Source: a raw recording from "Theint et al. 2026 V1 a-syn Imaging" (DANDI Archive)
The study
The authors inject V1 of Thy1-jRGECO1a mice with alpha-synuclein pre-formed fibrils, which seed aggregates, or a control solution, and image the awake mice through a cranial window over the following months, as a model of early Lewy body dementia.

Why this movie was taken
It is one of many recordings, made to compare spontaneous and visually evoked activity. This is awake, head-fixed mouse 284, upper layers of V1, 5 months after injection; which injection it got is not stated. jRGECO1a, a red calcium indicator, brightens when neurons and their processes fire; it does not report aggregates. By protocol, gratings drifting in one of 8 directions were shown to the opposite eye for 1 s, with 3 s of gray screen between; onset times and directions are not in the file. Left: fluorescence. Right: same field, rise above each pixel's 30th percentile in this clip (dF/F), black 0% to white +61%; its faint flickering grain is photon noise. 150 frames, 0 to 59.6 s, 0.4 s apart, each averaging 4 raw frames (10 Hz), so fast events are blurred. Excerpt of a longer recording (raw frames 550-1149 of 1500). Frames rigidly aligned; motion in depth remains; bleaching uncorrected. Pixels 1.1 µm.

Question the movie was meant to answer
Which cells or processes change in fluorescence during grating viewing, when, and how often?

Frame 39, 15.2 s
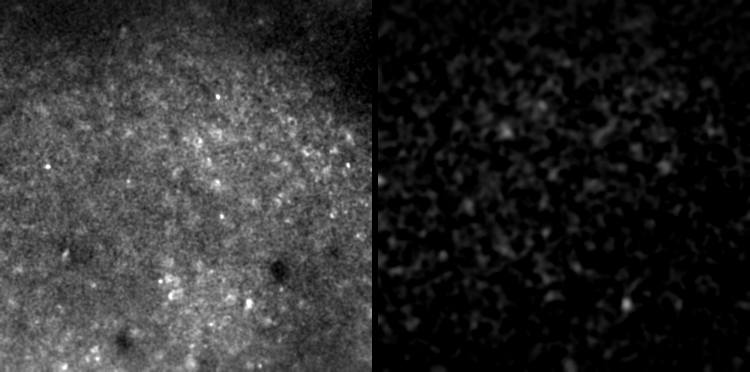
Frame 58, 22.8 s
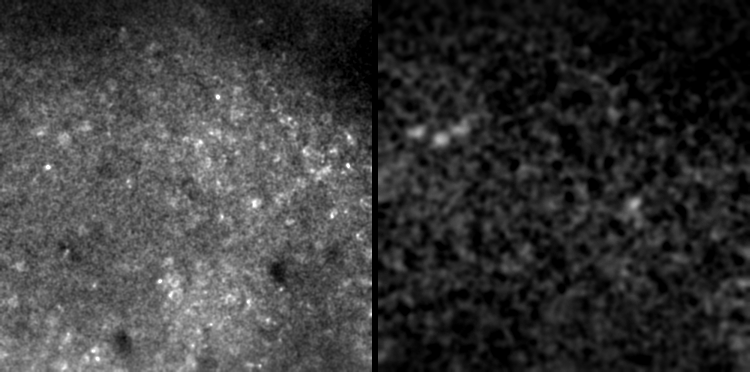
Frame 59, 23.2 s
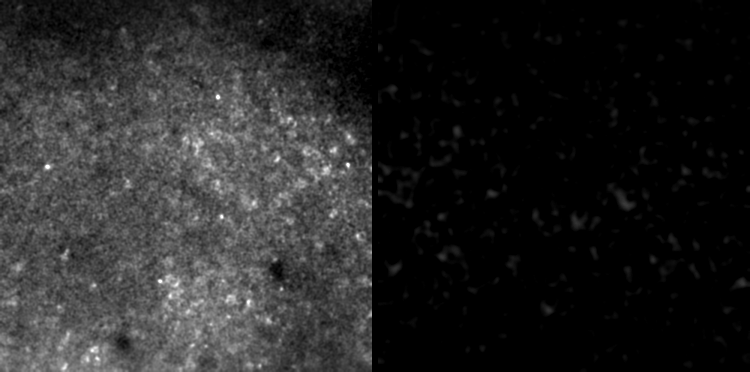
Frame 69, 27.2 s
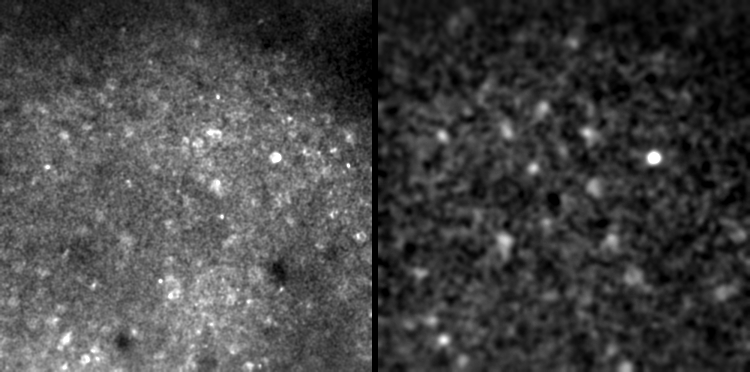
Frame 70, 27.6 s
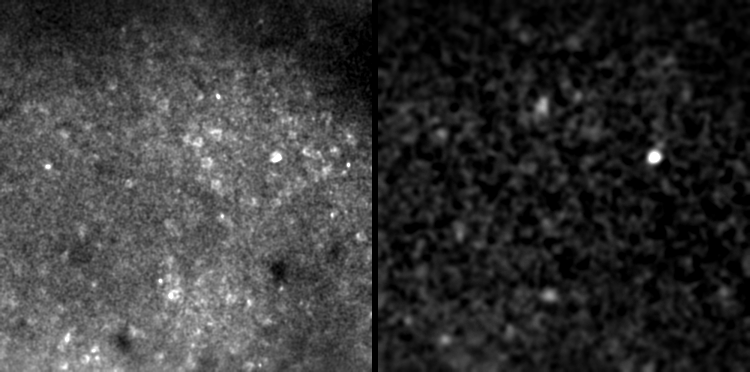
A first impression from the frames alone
All six broad neuropil surges fall in the same late part of the 4 s cycle, but only in some cycles. Seen in frames and notes: the broad rises listed at 10.8, 22.8, 27.2, 42.8, 51.6 and 54.8 s sit at 2.8, 2.8, 3.2, 2.8, 3.6 and 2.8 s of the cycle, so all six occupy three of ten possible time bins. The summary linked only three to this phase. Two pairs are exactly 12 s apart. Inference: the visual cycle may gate a widespread late event that then fails in most cycles. A grating offset response, rebound from inhibition, a stimulus-triggered arousal or movement, or a preferred grating direction could do this. The window was chosen after seeing the data, the surges were picked by eye, and a second grating recording reportedly lacks this excess, so coincidence remains possible.

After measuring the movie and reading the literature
Whole-field brightenings not confined to one cycle phase
In this one-minute clip of mouse visual cortex, only 7 of 17 whole-field brightenings found by a fixed rule fall in the claimed part of the four-second grating cycle, and nothing in the file says that this part comes late after a grating.

The deciding test, alignment to stimulus times, cannot be run: they are not in the file.

The first reader proposed that six broad brightenings all fall late in the 4 s grating cycle, gated by the stimulus and failing in most cycles. The brightenings exist: median rises are 4-9% over neighbouring frames across nearly the whole field. But the list is selective. The second brightest frame, at 8.4 s, and another at 12.8 s lie elsewhere in the cycle, while 51.6 s ranks 25th. By a fixed rule, 7 of 17 peaks fall in the claimed window against 5.1 expected (p=0.30), and mean brightness in that window is slightly below average (-0.25%). A permutation test for any favoured window gives p=0.77, yet finds one in 4 of 4 other grating clips and not in the spontaneous clip. 

Two results point the other way. Average brightness is not flat over the cycle (p=0.01), because of a dip just before the claimed window; without that bin, p=0.14. And cell onsets, scored against local background, favour clip phase 2.8 s: 31 of 142, p=0.011, although the best free period was 3.1 s and only 2 of 4 other grating clips lock by this measure. By inference this is a modest ordinary grating response. It may be to grating onset, because clip time 0 is arbitrary.

Cell onsets coincide with bright frames (rho 0.45), equally after phase is removed (0.43), and also before a black screen (0.34); mouse 308 shows none (-0.01). So some of the rise probably reflects shared activity without a stimulus gate, like the coherent neuropil fluctuations published for mouse V1 (PMC5519560). Nothing beyond that is shown to be new.

Part of the amplitude may not be neural. Dips equal rises, and the change scales with baseline. A fine spatial pattern repeats with brightness (r=0.40; weakly shared by rises and dips, r=0.16), which fits depth motion as well as activity. In-plane motion does not explain it. Fast recovery decides nothing, given a 110-180 ms half-decay.

Could processing create it? Rigid alignment and averaging four raw frames would not make field-wide brightening, but averaging blurs events into one 0.4 s step and limits phase precision. The dF/F panel hides dips by clipping at 0%, making two-sided fluctuation look like isolated surges. The excerpt makes clip phase arbitrary and leaves only 15 cycles.

Offset, rebound, arousal and direction remain untested, and the source paper could not be opened.

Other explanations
1. Axial motion, illumination or detector jitter supplies most of the amplitude: about 45%, not excluded, can coexist. For: equal peaks and troughs; change proportional to baseline (r=0.94); a fine spatial pattern tied to brightness repeats between odd and even frames (r=0.40, null 95% 0.10), and weakly between rises and dips (r=0.16, p=0.022), as axial motion would give. Neural activity could also give the odd/even result. Against: cell detections are one-sided (213 positive, 0 negative), and imposing unrelated gain on the frames does not move them (4 of 4 shifts; this tests scaling only). Rapid recovery does not decide: half-decay is 110-180 ms.
2. In-plane motion: under 5%. Residual displacement 0.24, 0.22, 0.23 px in high, mid and low frames.
3. Monitor light: under 10% in this clip (bin 5 minus bin 6 scales with tissue, intercept negative). Not excluded in mouse 308, where dark blocks rise 13.5% and others 8.4%.
4. Direction-selective onset response in some cycles: about 35% as a contributor. For: bin-7 cell onsets. Against: cells begin in bins 7-8 in 13 of 15 cycles, not only surge cycles, and field peaks do not lock.
5. Offset, rebound or late gated event: about 4%; no test possible here.

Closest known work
Nearest: PMC5519560 (passages opened). In mouse V1 layer 2/3, neuropil responds to drifting gratings and has stimulus-independent fluctuations coherent over at least 200 µm. Same: field-wide fluctuation during gratings only partly tied to the stimulus. Differs: OGB/GCaMP6s, known stimulus times, no synuclein model. Left as new: nothing shown here. 
PMC4537103 (passages opened): grating flashes cause an early and a long-delayed reactivation in V1; closest to the proposed late event, but with known timing and flashes. 
PMC6181368 (passages opened): Thy1-jRGECO1a grating responses, half-decay 110-180 ms. 
PMC7318612 (passages opened): axial shifts cause intensity fluctuations in awake mouse imaging, mainly in small structures. 
PMC8643497 (abstract seen only): cortical circuit dysfunction after synuclein seeding; not this event.

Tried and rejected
Rejected: my idea that one-frame recovery rules out calcium (half-decay 110-180 ms), although cell events here keep about 41% of peak one frame later and the field keeps none (peak-selected). Axial-pattern test failed on a script error, then run: positive, so axial motion stays open. The Rayleigh test on thresholded peaks is weak: at 1.5 SD it reaches p<0.05 in only 1 of 4 other grating clips; the permutation window test was therefore used as the main control. The cell-onset phase test reaches p<0.05 in 2 of 4 other grating clips (308 and 594; not 649, p=0.07, nor the sister clip 16235826, p=1.0), so its sensitivity varies. Converting clip phase by raw frame number did not align the movies (arithmetic).

